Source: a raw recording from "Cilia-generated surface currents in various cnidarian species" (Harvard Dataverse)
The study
The authors filmed live cnidarians of many groups after applying a concentrated suspension of fluorescent beads, to trace any water movement along the body surface. There are usually three specimens or colonies per species; no treatments or controls are recorded.

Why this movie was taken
It is one of three recordings of this species listed with 63-75 µm beads, part of the comparison across groups. P. axinellae is a zoanthid: colonial polyps, each with an oral disc fringed by tentacles. This is magnified colour-camera video under red fluorescence lighting. Beads are bright dots, clumps or clouds, and discs when out of focus; glow enlarges them. No tissue stain is recorded and cilia are not labelled. The round black border is the edge of the optics; the animal's orientation is unknown. The excerpt, chosen for a steady view, has 300 frames 0.1668 s apart (one in 5 kept), from 66.0 to 115.9 s of a 219 s video; bead application time and µm/pixel are unknown. Beads can also move by sinking, leftover flow or the animal's own movements, and can stick in mucus; whole-view shifts and focus or brightness changes can come from the camera or operator.

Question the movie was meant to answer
Do beads move along the surface of this polyp, and if so where, in which direction, and with or independently of the animal's own movements?

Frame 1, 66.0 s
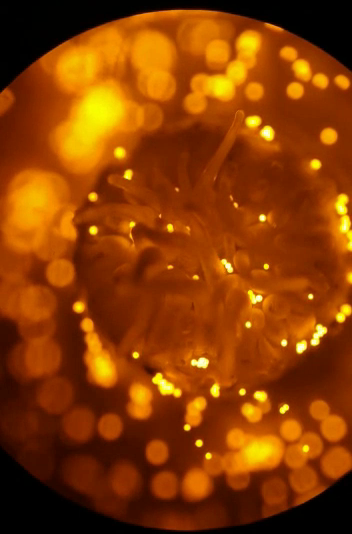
This is a zoanthid polyp, apparently seen from its oral side: slender tentacles crowd over a disc whose centre should hold the slit-like mouth leading to the pharynx and gut cavity. The polyp is a hydrostat: water held in the gut cavity stiffens the hollow tentacles, while muscle fibres in the epithelia and mesenteries bend and retract them. In other anthozoans, the outer epithelium also carries cilia and secretes mucus, and together these can carry particles outward for cleaning or toward the mouth for feeding. Neither cilia nor mucus is visible directly here, so the beads must report any surface transport, and steady travel across still tissue would be the telling sign.

At this moment the polyp is at least partly open. One tentacle stands out straight, so it is probably inflated, while others curve or lie across the disc and hide the mouth. Single beads and small clusters sit among the tentacles, and more line the polyp's rim, with tight clumps that mucus may be binding. Outward clearance could have produced this rim, but so could beads settling or catching at the edge. The blurred discs around the polyp are beads outside the focal plane, not necessarily on its tissue. A single frame cannot show flow.

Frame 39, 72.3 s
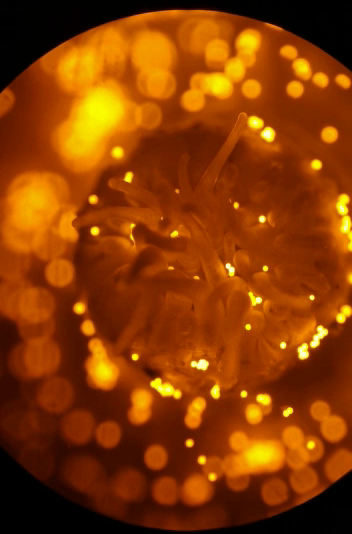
The polyp shifts its tentacles slightly, and most beads on its crown and rim move by less than half a bead width, so this interval gives no sign of sustained transport across the disc. The clusters near the rim largely hold their arrangement, suggesting that they have settled, wedged between tentacles or stuck in mucus. Mid-disc tentacles bend and come more clearly into view between 69.2 and 70.2 s, probably by muscular bending with water moving inside them, though a small focus change may contribute. One bead among them shifts by about its own width and may simply ride on tissue.

The exception is a file of three beads just outside the rim, which moves about two and a half to three and a half bead widths away from the polyp. It keeps its line, but its outer gap widens by about a quarter, as in a stretching mucus strand or a sheared current. The advance is uneven: fast at first, then an abrupt shared step of about a bead width at 69.0–69.8 s, near that tentacle change. Loosely held beads at and just outside the rim edge outward too, by most of a bead width, so water or mucus may couple them to the file. Tentacle motion might push the water, and sinking or leftover flow remains possible. Ciliary outflow is not established.

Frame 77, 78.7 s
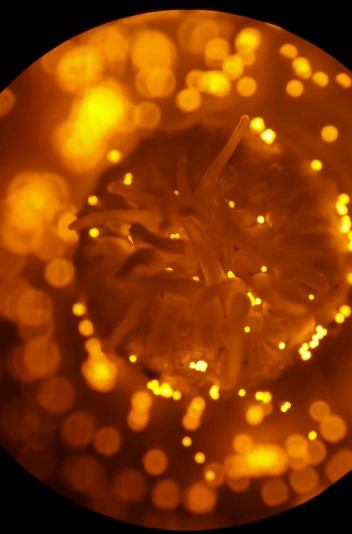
The polyp keeps its tentacles in slow motion, and the water around it is not moving as one sheet. One tentacle reaching past the rim lengthens slightly, probably by muscle action on its fluid-filled interior, while shifting mid-disc tentacles partly hide a small bead cluster. Most beads on the crown and rim move little, or by amounts that tentacle motion could explain, so surface transport still isn't evident.

The three-bead file creeps farther out until about 74.5–75.5 s, then turns slightly back toward the polyp while also drifting sideways. This weakens the idea of a sustained outward stream carrying it. Nearby, a lone bead travels steadily toward the rim while several defocused beads drift away from it. Opposite motions at what are probably different depths suggest sheared or circulating water rather than a camera shift. Cilia could contribute, as could tentacle stirring, sinking, leftover flow or convection; the beads here don't separate these.

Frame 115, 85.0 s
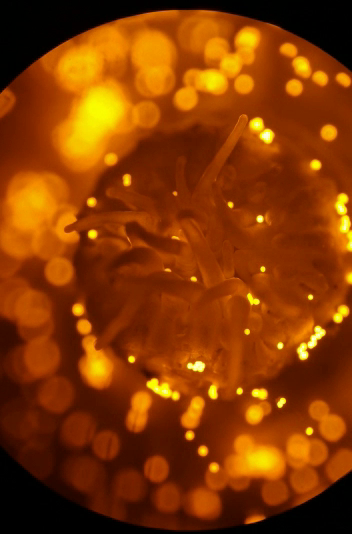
The polyp keeps extending tentacles while most beads on it ride along, so broad transport along its surface still isn't evident. One tentacle uncurls past the rim beside a bead clump, its tip emerging by about 81 s, and the one reaching out on the same side of the crown extends slightly; muscle squeezing fluid into their hollow interiors is a likely cause. Most crown and rim beads shift together by less than half a bead width, keeping their arrangement, as expected if they are lodged or stuck in mucus. One isolated crown bead beside a blunt tentacle instead edges toward the rim by nearly half its width while its neighbours hardly move that way, too little to tell transport from local tissue motion. Mid-disc beads that vanish do so where tentacles cross, so they are probably hidden rather than ingested.

The three-bead file now moves steadily back toward the rim, still in formation and drifting sideways, and loosely held beads at and just outside the rim move about a bead width inward and sideways as well. The lone bead also continues inward, while some defocused beads nearby move outward. This persistence strengthens the case for sheared or recirculating water, with no clear link to tentacle strokes. Cilia could help drive it, but convection or leftover flow would look similar.

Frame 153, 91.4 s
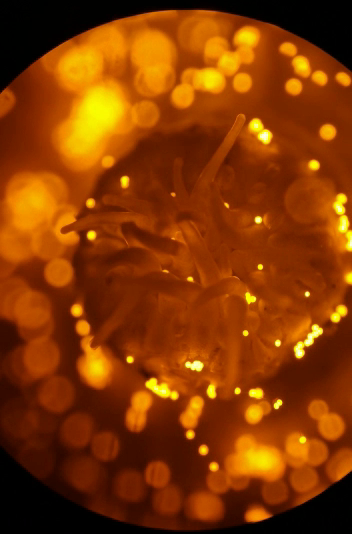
The polyp makes a small, quick contraction in one sector of its crown, then the water beyond the rim reverses. Between about 85.0 and 86.3 s, four separate beads or clusters in that sector jump together by a third to half a bead width and do not spring back, while a bead on the sector's far side edges toward them. Tissue drawn together this fast is probably local muscle pulling, not a current, and beads elsewhere on the crown move less. Transport along the tissue is still not evident, except that one isolated crown bead lags this jump and keeps its slow outward creep.

The lone bead stops approaching at about 86 s and accelerates away from about 88 s. The three-bead file slows its return from about 87 s, turns near 89 s and barely starts back outward by 91.4 s. Turns within about 3 s of each other make slow back-and-forth water motion more likely than the steady recirculation I favoured earlier; the contraction may only coincide with them.

A strongly defocused bead, probably well above the polyp, crosses the rim at about 87 s and sweeps over the edge of the crown, curving outward again at the end. It travels over half the crown's width in about 5 s, passing above slow beads, and its disc shrinks as if it were sinking toward the tissue. Faster flow thus probably lies overhead. Convection, leftover flow or slow body movements remain possible drivers; cilia aren't excluded.

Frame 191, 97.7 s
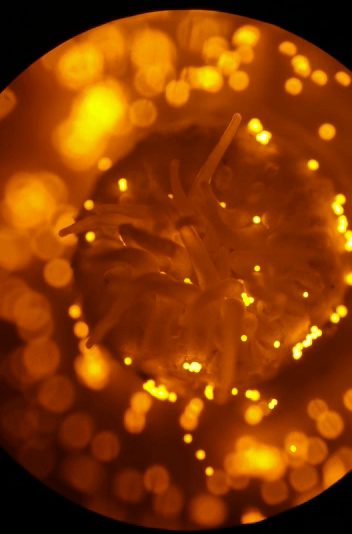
The polyp leans a little further while the water around it finishes another swing, and most beads on the crown and rim again move only slightly together. The lone bead moves outward fastest at first, slows, and stalls beyond the rim at about 96–97 s; the three-bead file also creeps outward, nearly stopping by the end, as both drift sideways. The strongly defocused bead above the crown curves back out over the rim and leaves view by about 94 s. This strengthens the case for back-and-forth water motion: the file nears its second outward limit about 23 s after the first, though one cycle can't establish a rhythm. Slow body movements or sloshing could drive it; steady ciliary pumping alone would not readily explain the reversals.

The isolated crown bead beside a blunt tentacle now creeps toward the rim faster, by most of its width, while nearby beads move about a third as far that way. The adjacent tentacle straightens past the rim and the blunt one shifts outward, each by roughly half the bead's advance. Moving tissue may therefore carry it part of the way, and the rest could be sliding mucus, rolling or local ciliary transport.

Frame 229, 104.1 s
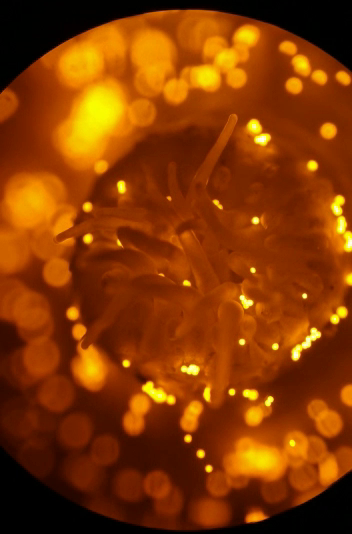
The polyp leans slightly as a whole, and its beads go with it. Tentacle tips on several sides of the crown share one sideways drift, moving on average about one and a half times as far as the rim beads, while nearby defocused beads in the water stay still or move differently. That makes a camera shift unlikely and fits a slow tilt, with raised tissue moving somewhat farther, probably through gentle contraction of body-wall or mesentery muscles. The lean continues the direction crown beads were already drifting, so it is gradual and not a new movement. Crown beads largely keep their arrangement, so they still appear lodged or stuck in mucus; two beads beside tentacles become better exposed, probably uncovered rather than newly delivered.

Beyond the rim, the lone bead turns back and creeps steadily toward the polyp by most of its width. The outermost bead of the file also edges inward while the innermost holds still, so the file is not moving rigidly. This renewed reversal supports back-and-forth water motion, and the lean makes body movement a plausible contributor, though a one-way lean doesn't itself explain the reversals.

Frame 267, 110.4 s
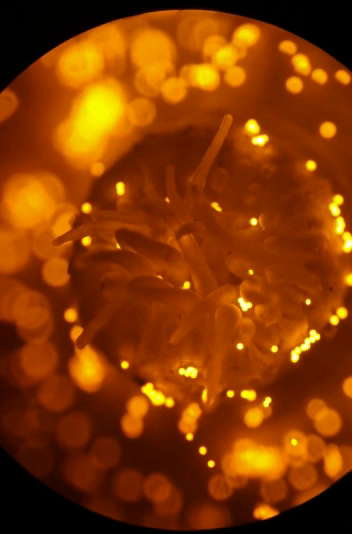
The polyp still leans slowly as a whole, but one bead on its crown now moves against that lean, giving the clearest hint yet of transport along the surface. Tentacle tips around the crown move a bit less than twice as far as the rim beads, as expected if raised tissue tilts most. Most crown beads ride with the lean. The exception, a small isolated bead partway between disc and rim, creeps outward by about its own width, fastest from roughly 105 s, against the neighbouring tissue's drift, then slows. Cilia or moving mucus could carry it, but so could sliding, rolling or a local tissue fold; one bead can't establish a ciliary route.

The tentacle crossing the rim swings sideways and partly covers a bead cluster there, probably by bending muscle, with no visible pickup. Beyond the rim, the three-bead file edges inward and sideways, its outermost bead moving most, while the lone bead stalls after about 107 s. Their timing differs by a few seconds, so the water is not swinging as a single mass.

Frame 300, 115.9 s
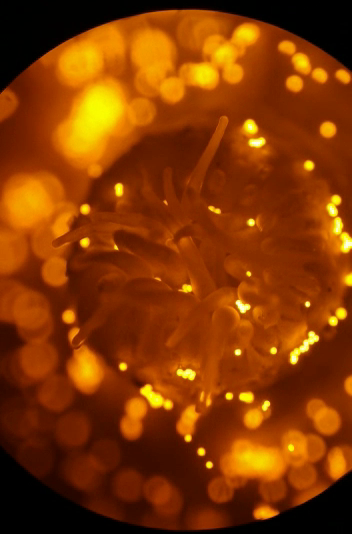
The polyp keeps leaning the same way while an isolated crown bead beside two blunt, foreshortened tentacles creeps toward the rim, adding to the evidence for local outward movement. It travels about its own width, mostly after about 112 s, two and a half to three times as far as nearby beads, so the shared lean alone doesn't explain it. The larger blunt tentacle beside it also bends outward, by at least half as far, so dragging tissue is a serious alternative to cilia or sliding mucus; rolling is another. Most other crown and rim beads still move together by a fraction of a bead width, and the beads that become better exposed mid-disc are probably uncovered by tentacles.

The tentacle crossing the rim swings sideways and extends between beads, probably through muscle acting on its fluid-filled interior, without visibly picking them up. Beyond the rim, the lone bead moves outward again, and the three-bead file ends its inward swing at about 112 s and starts back out. It reverses while the crown beads drift steadily one way, so the lean does not simply carry it; this second in-and-out cycle supports slowly oscillating water. Overall, surface transport remains slow, local and unproven here, with no sustained stream across the polyp.

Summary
The polyp works as a hydrostat: fluid in its gut cavity stiffens hollow tentacles, which muscle bends. The beads show how little it moved particles. It was partly open at 66.0 s, and over 50 s it slowly extended tentacles without retracting. One past the rim uncurled by about 81 s and kept lengthening. A sector of the crown twitched at about 85–86 s. From about 75–80 s the whole crown leaned steadily one way, without swinging back, and its beads moved with it, so most seem lodged between tentacles or held in mucus. One isolated crown bead crept outward beyond this lean from about 73 s, and a second did so at about 105–110 s.

Water near the rim moved differently. A three-bead file reached outward limits near 74.5 and 99.5 s and inward limits near 89 and 112 s, a cycle of roughly 24 s; a lone bead turned about 3 s ahead. The first swing was the largest. At about 87 s a defocused bead swept over slow crown beads, so faster flow probably lay overhead. Tentacles brushed beads with no visible capture. What drives the water remains unknown.

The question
The movie answers partly. Most crown and rim beads are not transported; comparing 66.0 with 115.9 s, they mainly follow the polyp's lean, by about one to three bead widths. The clearest exception lies beside two blunt tentacles. It is one bead throughout and moves toward the rim by about three bead widths more than its neighbours, gradually from about 73 s to the end. The smaller blunt tentacle beside it also shifts outward, but the bead outruns that by about two widths. The movement is thus independent of the shared lean, but tissue dragging, rolling or sliding mucus could still explain it. No bead is seen moving toward the mouth, which stays hidden. Reversing beads beyond the rim show water motion, not surface transport. The movie does not establish cilia as the cause.

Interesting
First, defocused beads spread away from the polyp beyond two opposite sides, while others farther round stay nearly still. Several slow to about a third of their early speed after 85 s, and the file's later swings are smaller than its first. Fading leftover flow fits both better than a sustained pump, with moderate confidence. Repeating the recording after a long rest, with and without the polyp, would test it.

Second, the exceptional bead's pace relative to its neighbours is probably about 4–5 micrometres per second, judged from bead size. Small tracers beside black coral tissue average 271–341 micrometres per second (PMC13319206). Such large beads may not track ciliary flow, but creeping mucus or tissue fits better, with low confidence. Stained mucus plus smaller beads and tissue landmarks could separate these.

Third, most tentacle shafts here look bare while beads collect between tentacles and at the rim, and contact brings no capture. Specimen 2 carries chains of beads along its tentacles, so bare shafts are not general. Weak adhesion, bead supply or missing food cues could explain the difference; confidence is low. Comparing plain and prey-extract-coated beads would test it.

